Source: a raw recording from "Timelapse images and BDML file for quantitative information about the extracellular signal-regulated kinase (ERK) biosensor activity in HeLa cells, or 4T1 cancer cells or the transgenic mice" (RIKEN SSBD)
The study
The depositors use hyBRET-ERK, a biosensor carrying YFP, CFP and the luciferase RLuc8, whose yellow/cyan emission ratio rises when ERK phosphorylates it. It can be read by fluorescence or bioluminescence. 4T1 mouse mammary cancer cells expressing it were injected into the tail vein of nude mice, and metastases were imaged 2-3 weeks later.

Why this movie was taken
It is the drug-treated recording, with a vehicle-only mouse as its companion. An anaesthetised BALB/c nude mouse (head at bottom) received the luciferase substrate diacetyl coelenterazine-h with the MEK inhibitor PD-0325901 (5 mg/kg) intravenously before frame 1; the delay is unknown and there is no pre-injection frame. Left: bright-field reference. Middle: summed cyan and yellow luminescence (grey), which depends on substrate supply and tumour size and depth. Right: yellow/cyan ratio as hue, blue 0.25 (lower ERK activity) through green to red 0.70 (higher), with brightness following luminescence. Compare hue over time at one site, not between sites; very dim signal is unreliable. Nine frames, 5 min apart, 0-40 min from the first; each exposure lasts 4 min. Images were filtered, smoothed and background-subtracted. Channel identity is inferred; pixel size unknown.

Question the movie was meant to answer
Does the yellow/cyan ratio at individual metastases change over time after the MEK inhibitor, and if so, where and when?

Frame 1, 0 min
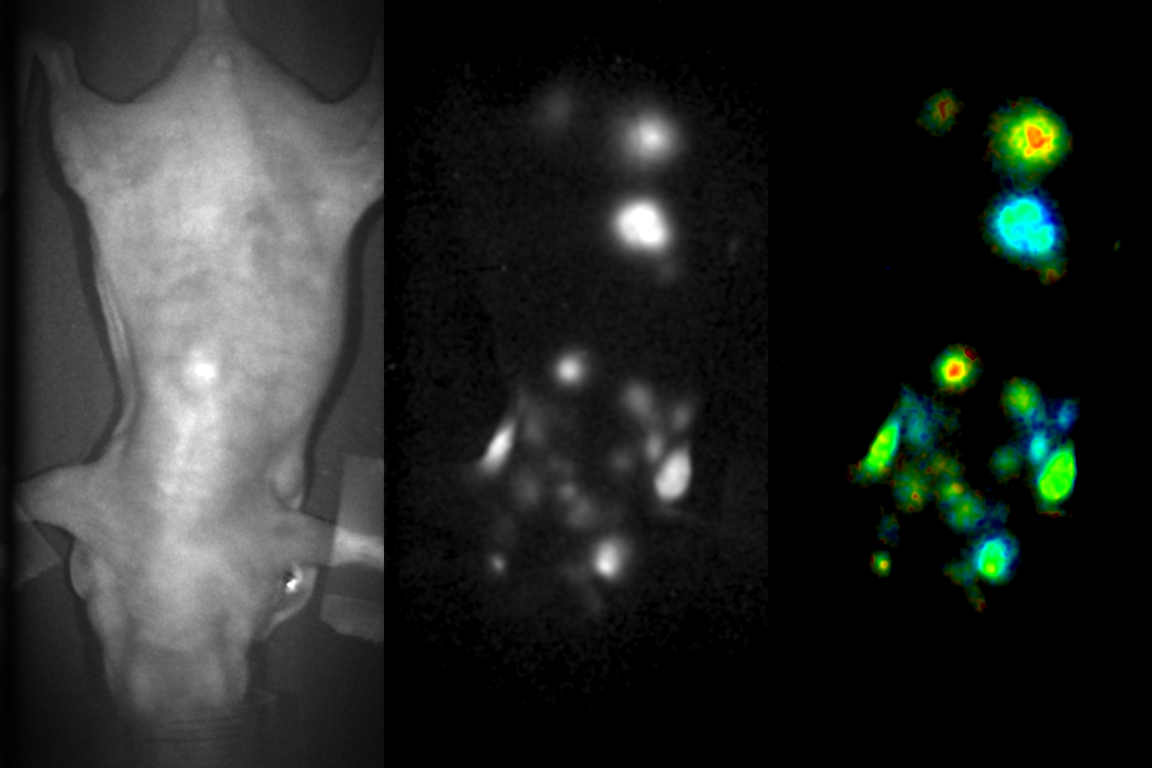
Metastatic 4T1 mammary cancer cells are growing at many sites in this mouse, and each colony reports its own ERK activity. In these cells, growth-factor receptors and Ras–RAF signalling activate MEK, which phosphorylates ERK; active ERK then drives proliferation and survival programmes. When ERK phosphorylates hyBRET-ERK, the sensor changes conformation and its yellow/cyan emission ratio rises. RLuc8 powers that emission by oxidising the circulating substrate, so only sensor-bearing tumour cells that blood-borne substrate reaches should glow. PD-0325901 blocks MEK, so as ERK's phosphatases and those acting on the sensor outpace the kinases, the ratio should fall.

Substrate has already reached colonies from the hindquarters to the shoulders and neck, with a dense cluster around the chest. Tail-vein cells typically lodge first in lung capillaries, so some chest foci are probably lung tumours, though this projection cannot prove it. The ratio is high in the cores of a mid-trunk colony and the most tailward bright one, intermediate in several chest colonies, and low in the brightest hindquarter colony. These differences need not reflect ERK, because overlying tissue and blood attenuate the two emissions unequally; haemoglobin has an absorption peak near 540 nm, close to the yellow emission (PMC11685682), so depth could shift the ratio in either direction. Since the drug is already aboard, this is a reference point, possibly after inhibition has begun, not an untreated baseline.

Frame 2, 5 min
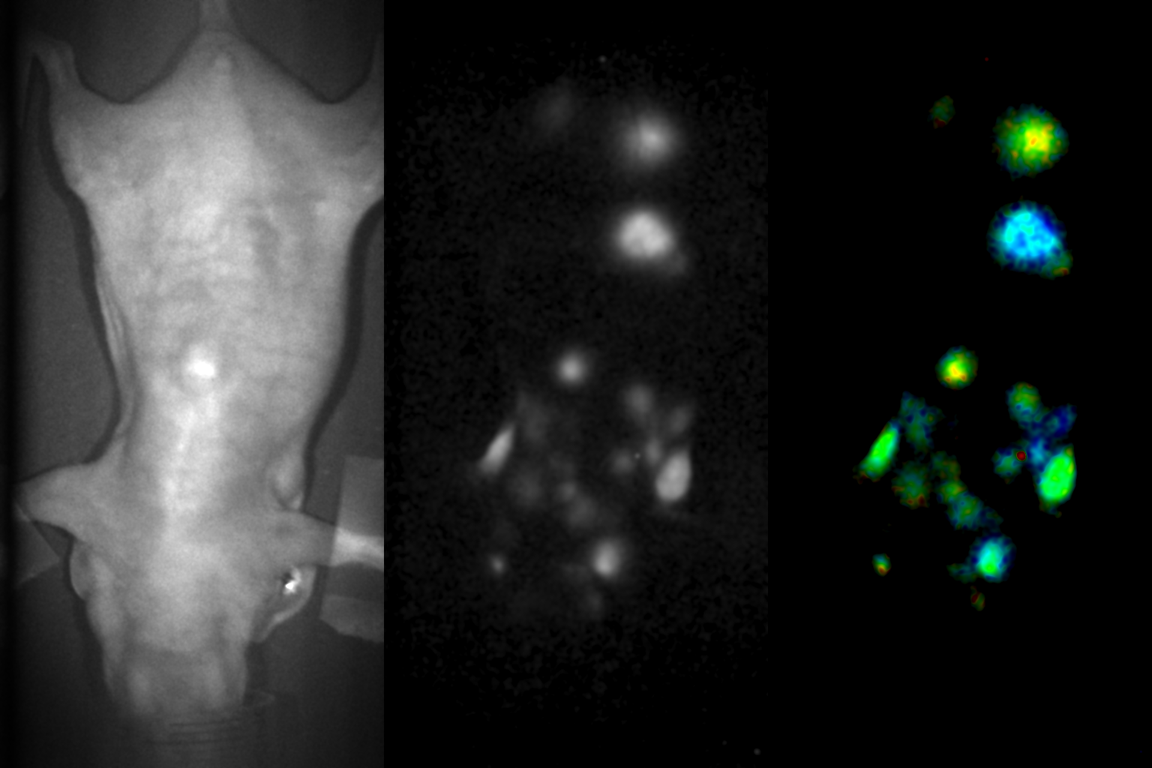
ERK activity is probably already falling across the metastases, because the yellow/cyan ratio drops in well-lit colonies far apart in the body. The high-ratio cores of the mid-trunk colony and the most tailward bright colony step down by about 0.05 to mostly intermediate-high values. Both elongated chest-flank colonies, the bright colony nearest the neck and the brightest hindquarter colony also shift lower. Such a broad, same-direction change fits a blood-borne MEK inhibitor: phosphatases strip existing phosphate from ERK and the sensor while little is replaced, which can take only minutes. In the companion vehicle mouse, unsaturated foci show no common shift over the same interval; some rise and some fall.

Luminescence also drops to about half in the main colonies, most likely as substrate is consumed and cleared. The ratio should largely cancel that loss. In the vehicle mouse, two hindquarter foci later dim by more than half without a lasting ratio fall, so dimming alone is a poor explanation in bright colonies. The brightest hindquarter colony moves headward while its neighbours stay put; it may sit on a mobile abdominal organ, and altered tissue depth could contribute to its ratio change.

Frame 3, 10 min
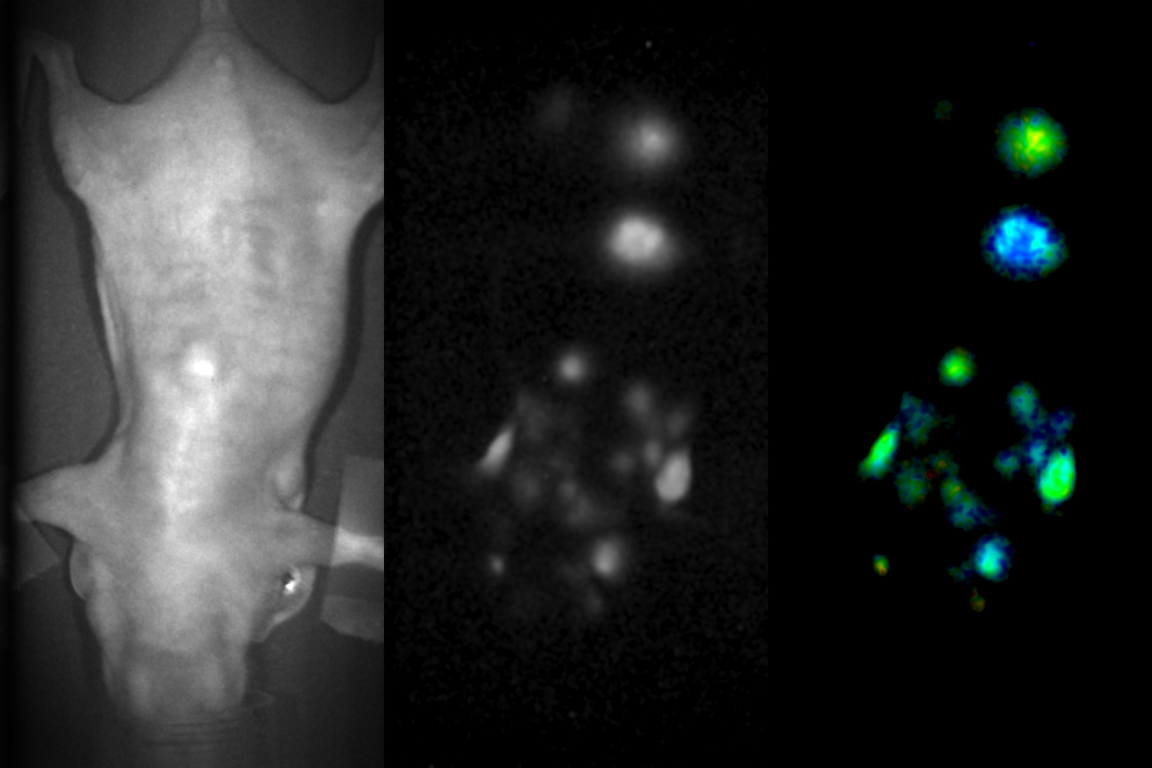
ERK activity probably continues to fall across the metastases, since the ratio drops again at separate sites. The mid-trunk colony loses its remaining high-ratio core and settles at intermediate values, while the most tailward bright colony keeps only a small raised centre. Both elongated chest-flank colonies, a smaller chest colony and the bright colony nearest the neck also shift lower. Luminescence slips only a little in most of these colonies, although the mid-trunk and neck-side ones lose roughly another fifth. The ratio therefore keeps falling after most of the dimming is over, further weakening dimming as the cause.

A decline spread over successive exposures fits sustained MEK block. Drug entry into each tumour, ERK dephosphorylation and then sensor dephosphorylation could all add delay, and this movie cannot separate them. The small focus near the shoulder has not joined this step, but its signal is dim, like that of its neighbours, and too noisy to judge.

The brightest hindquarter colony drops further but again moves headward, now also toward the midline, and its outer edge merges with a small neighbour. Gut or other organ movement may be altering its depth, so its fall is weaker evidence for ERK inhibition.

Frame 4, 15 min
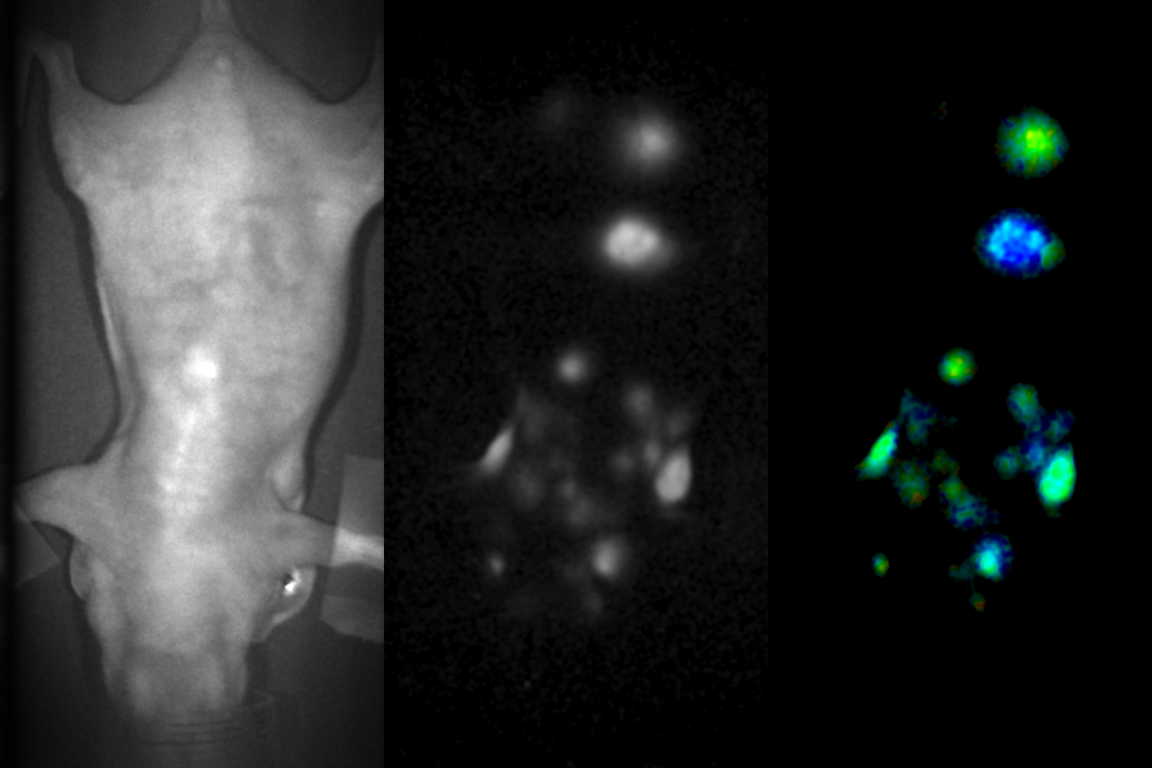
ERK activity is probably still edging down in some metastases, but the fall is slower and no longer uniform. Both elongated chest-flank colonies shift modestly to lower ratios while their luminescence holds, and the most tailward bright colony loses a little of its raised centre. The mid-trunk colony stays intermediate, with only small raised specks that look like noise. Such slowing is expected if most accessible MEK is already blocked and phosphatases have removed much of the sensor's phosphate, although uneven drug delivery could also separate the sites.

The brightest hindquarter colony drops slightly further across its core and shifts toward the midline, while a sharply bounded, higher-ratio patch appears on its outer side. This is probably the small neighbour, which glowed there with a higher ratio from the start, becoming distinct again as the mobile tissue shifts. The two emissions share one split-view camera image, so a delay between them cannot explain the edge. Movement within a 4 min exposure still mixes light from the two colonies, so neither the patch nor the core's small fall securely reports ERK activity.

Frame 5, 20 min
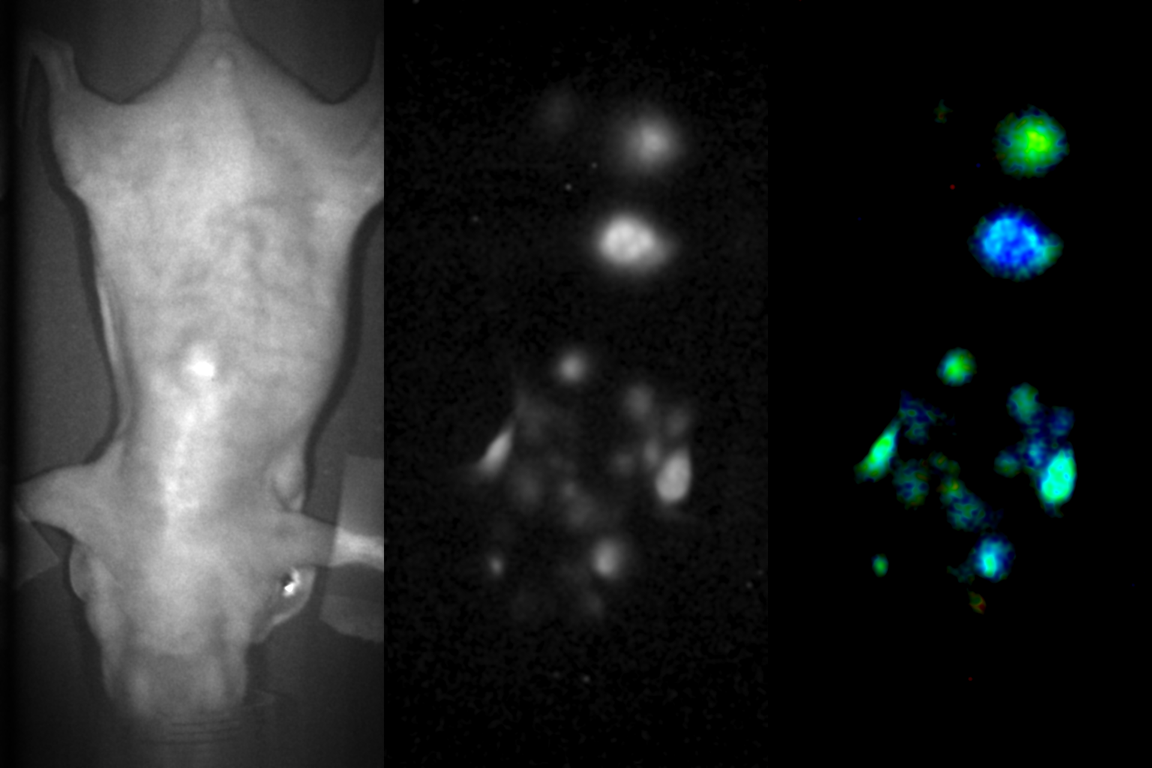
ERK activity is probably still falling in the mid-trunk and chest metastases, so the slower change at 15 min was not yet a floor. The mid-trunk colony loses its raised specks and shifts lower, most clearly toward its edge. Both elongated chest-flank colonies and the small isolated chest colony also edge down, while luminescence in the brighter of these sites holds nearly steady. This gradual tail fits phosphatases removing the last phosphate from ERK and the sensor while MEK stays blocked, perhaps with drug still entering less perfused tumour. Dimmer chest foci appear to follow, but their signal is too weak to count.

The most tailward bright colony still has a raised centre, but it edges down by about as much as the flank colonies. Its higher level could be an optical offset and need not mean that drug reaches it later.

The brightest hindquarter colony stays low while its luminescence rises by about a fifth, much more than at other sites, as expected if it has moved under less tissue. The higher-ratio patch beside it blends into a lower-ratio margin, which favours shifting overlap with the small neighbour over a local ERK pulse.

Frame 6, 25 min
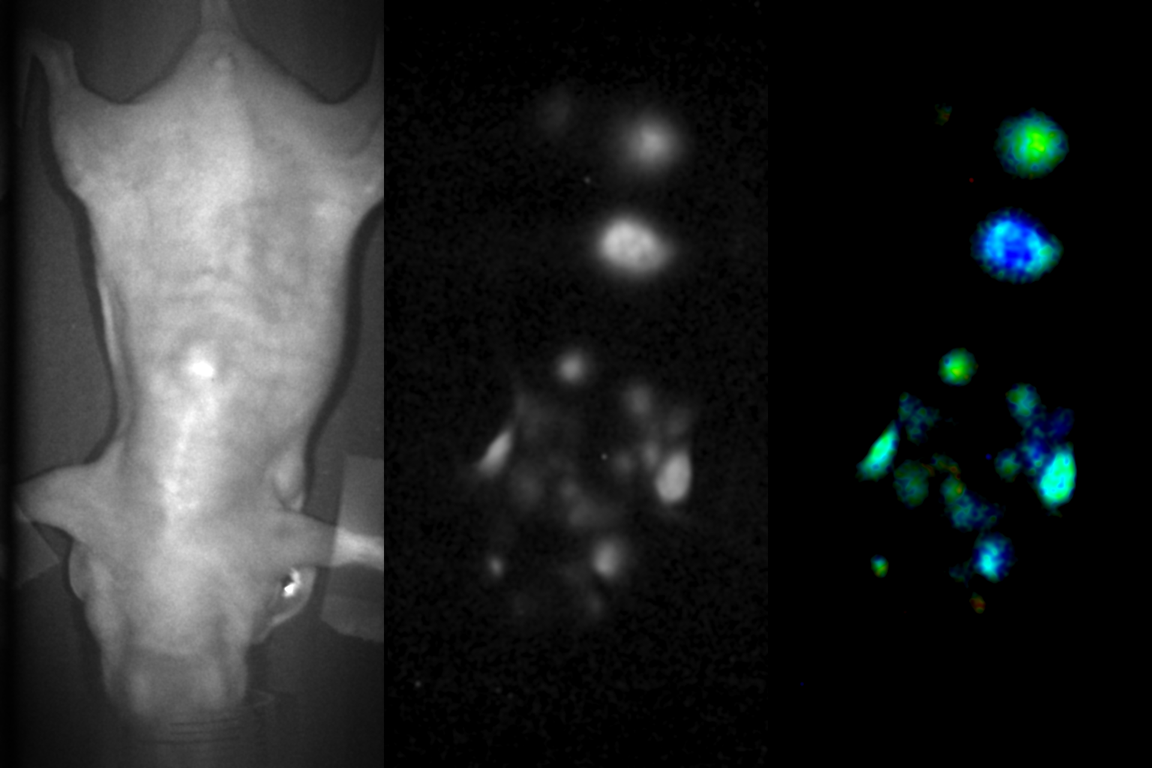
ERK activity in most metastases now appears to be approaching a low steady state, because the ratio takes only small downward steps at well-lit sites. The elongated colony on the flank opposite the larger one edges down, losing some of its higher-ratio margin, and the most tailward bright colony and the one nearest the neck fall by a similar amount, about 0.02. The larger flank colony holds nearly steady. With MEK blocked, the sensor probably settles where residual phosphorylation balances phosphatase activity, though reaching that balance does not prove ERK is fully silent.

The mid-trunk colony regains a small raised speck, so part of the decline I described there at 20 min was probably noise. No site shows a convincing rebound, which suggests drug exposure is still sufficient to hold MEK down.

The brightest hindquarter colony drifts slightly headward again and its low-ratio core deepens in patches; moving tissue still makes this a poor ERK readout.

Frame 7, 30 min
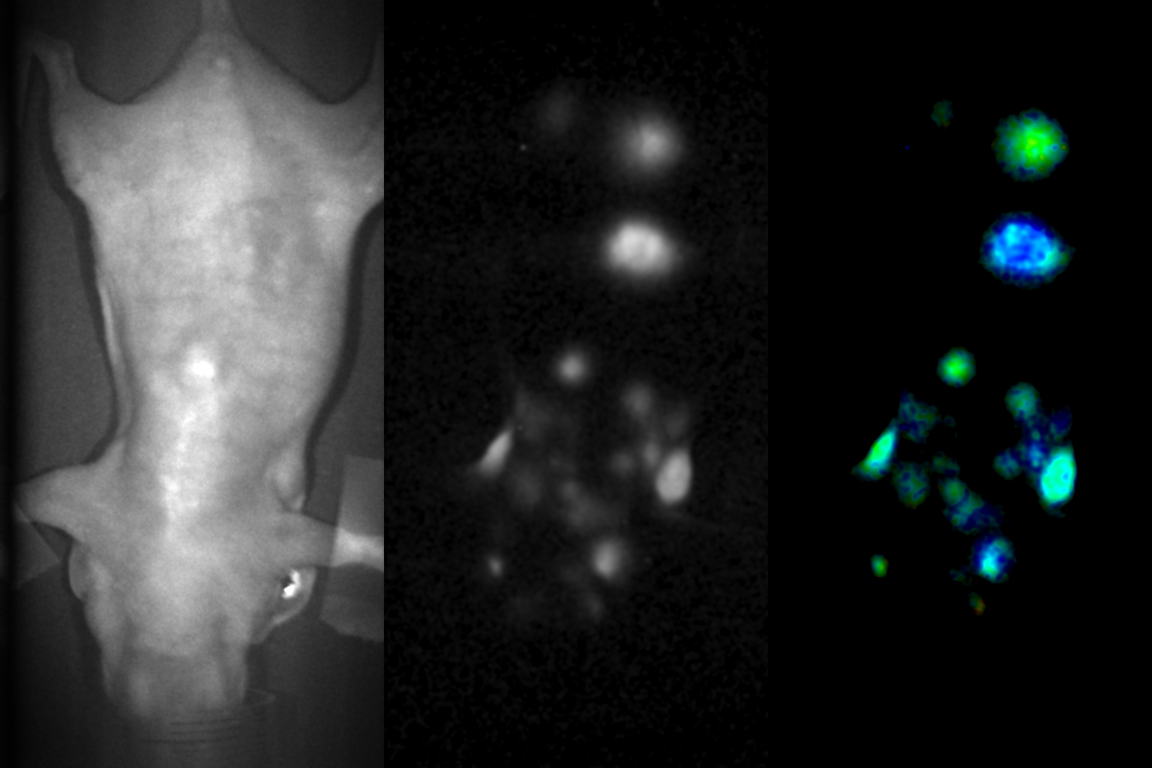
ERK activity in the metastases probably remains near its new low steady state, since no well-lit colony makes a convincing step in either direction. The larger chest-flank colony holds its ratio, and the mid-trunk colony and the most tailward bright colony keep intermediate values, with their small raised specks fading slightly. The opposite flank colony shows a slightly higher core, but this is no larger than earlier flicker. Luminescence rises together by roughly a tenth in the main colonies, perhaps from a small increase in substrate supply, yet their ratios do not follow. Continued MEK block offset by a little residual phosphorylation is therefore a reasonable explanation. A site-specific optical offset could keep some plateaus higher than others, so they need not mark drug-resistant tumours.

The brightest hindquarter colony shifts back away from the midline, and its low-ratio core rises slightly. That partly reverses the deepening I described at 25 min, which therefore more likely came from tissue movement or noise than from further ERK loss.

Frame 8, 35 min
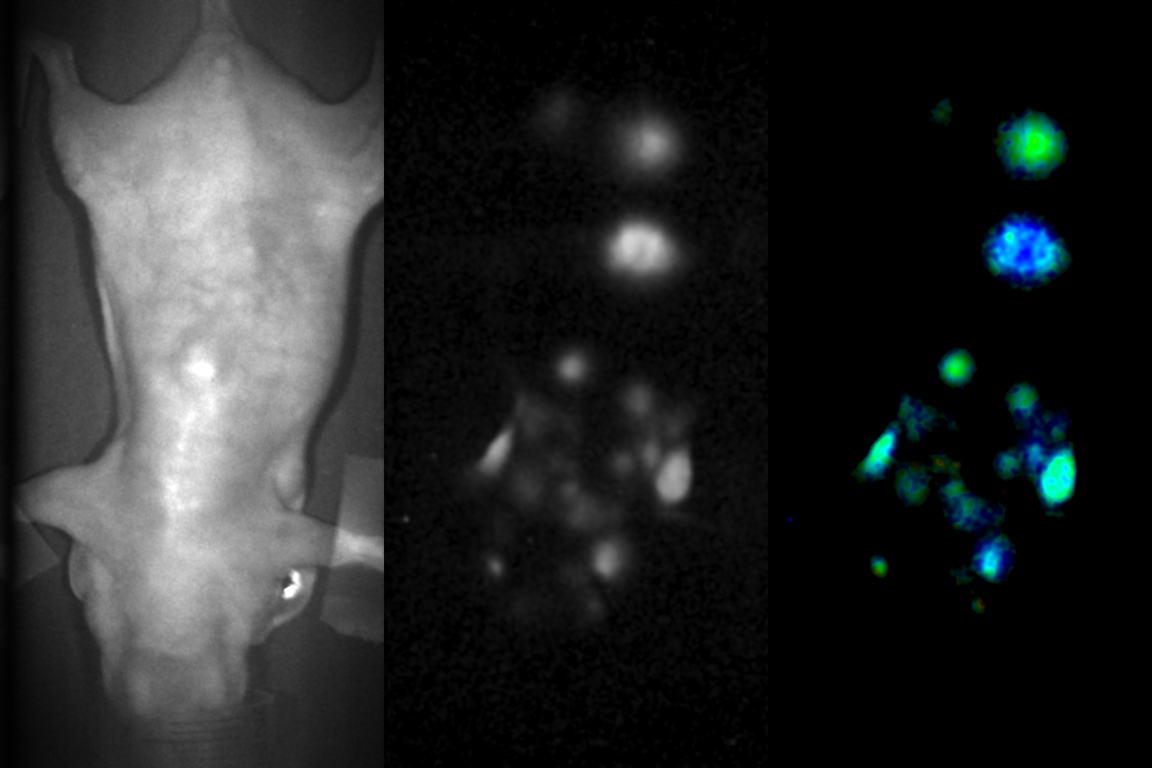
ERK activity in the metastases probably stays near its low steady state, with the well-lit colonies showing only small changes and none rebounding. The opposite flank colony loses the slightly higher core it showed at 30 min, confirming that as flicker, while the larger flank colony and the mid-trunk colony hold. The most tailward bright colony's raised centre eases a little lower. That could be a last slow loss of sensor phosphate in a tumour that receives drug late, but one small step cannot establish it. Sustained MEK block, with the pathway's feedback not yet visibly restoring ERK signalling, fits this pattern.

A few high-ratio specks appear in a faint chest focus near the midline. They sit where luminescence is too weak for a reliable ratio, so they are not evidence of ERK reactivation. The brightest hindquarter colony's low-ratio core becomes patchier and deepens again, consistent with the back-and-forth fluctuation seen since 25 min.

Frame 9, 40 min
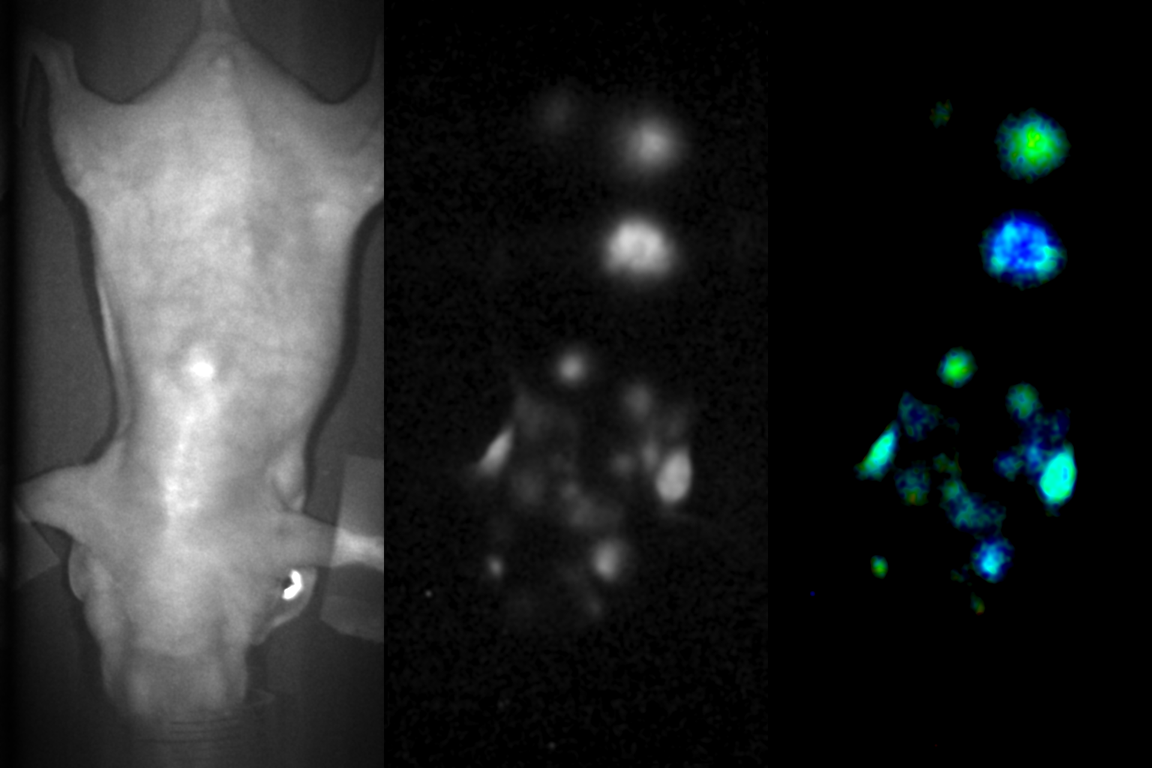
ERK activity in the metastases probably remains low and steady as the recording ends, since the larger chest-flank colony, its opposite partner and the mid-trunk colony hold their ratios apart from small flicker. The most tailward bright colony keeps its raised centre, so the slight easing I noted at 35 min was probably flicker rather than late drug arrival. The high-ratio specks in the faint midline chest focus fade while another appears in a neighbouring dim focus, as expected of noise.

The brightest hindquarter colony changes outline and gains patchy higher-ratio margins around a low core, which again fits shifting tissue better than local ERK recovery.

Across the movie, the ratio falls at separate sites mainly over the first 10–20 min, takes a last small step by 25 min, then levels off without a convincing rebound. That fits sustained MEK block balanced by residual phosphorylation. The vehicle mouse supports the drug as the cause: its unsaturated foci show no common early fall, and by 30 min most differ from their start by much less than the tumours here. It is one animal, its luminescence almost vanishes by 40 min, and the unseen pre-injection level leaves the full drop unknown.

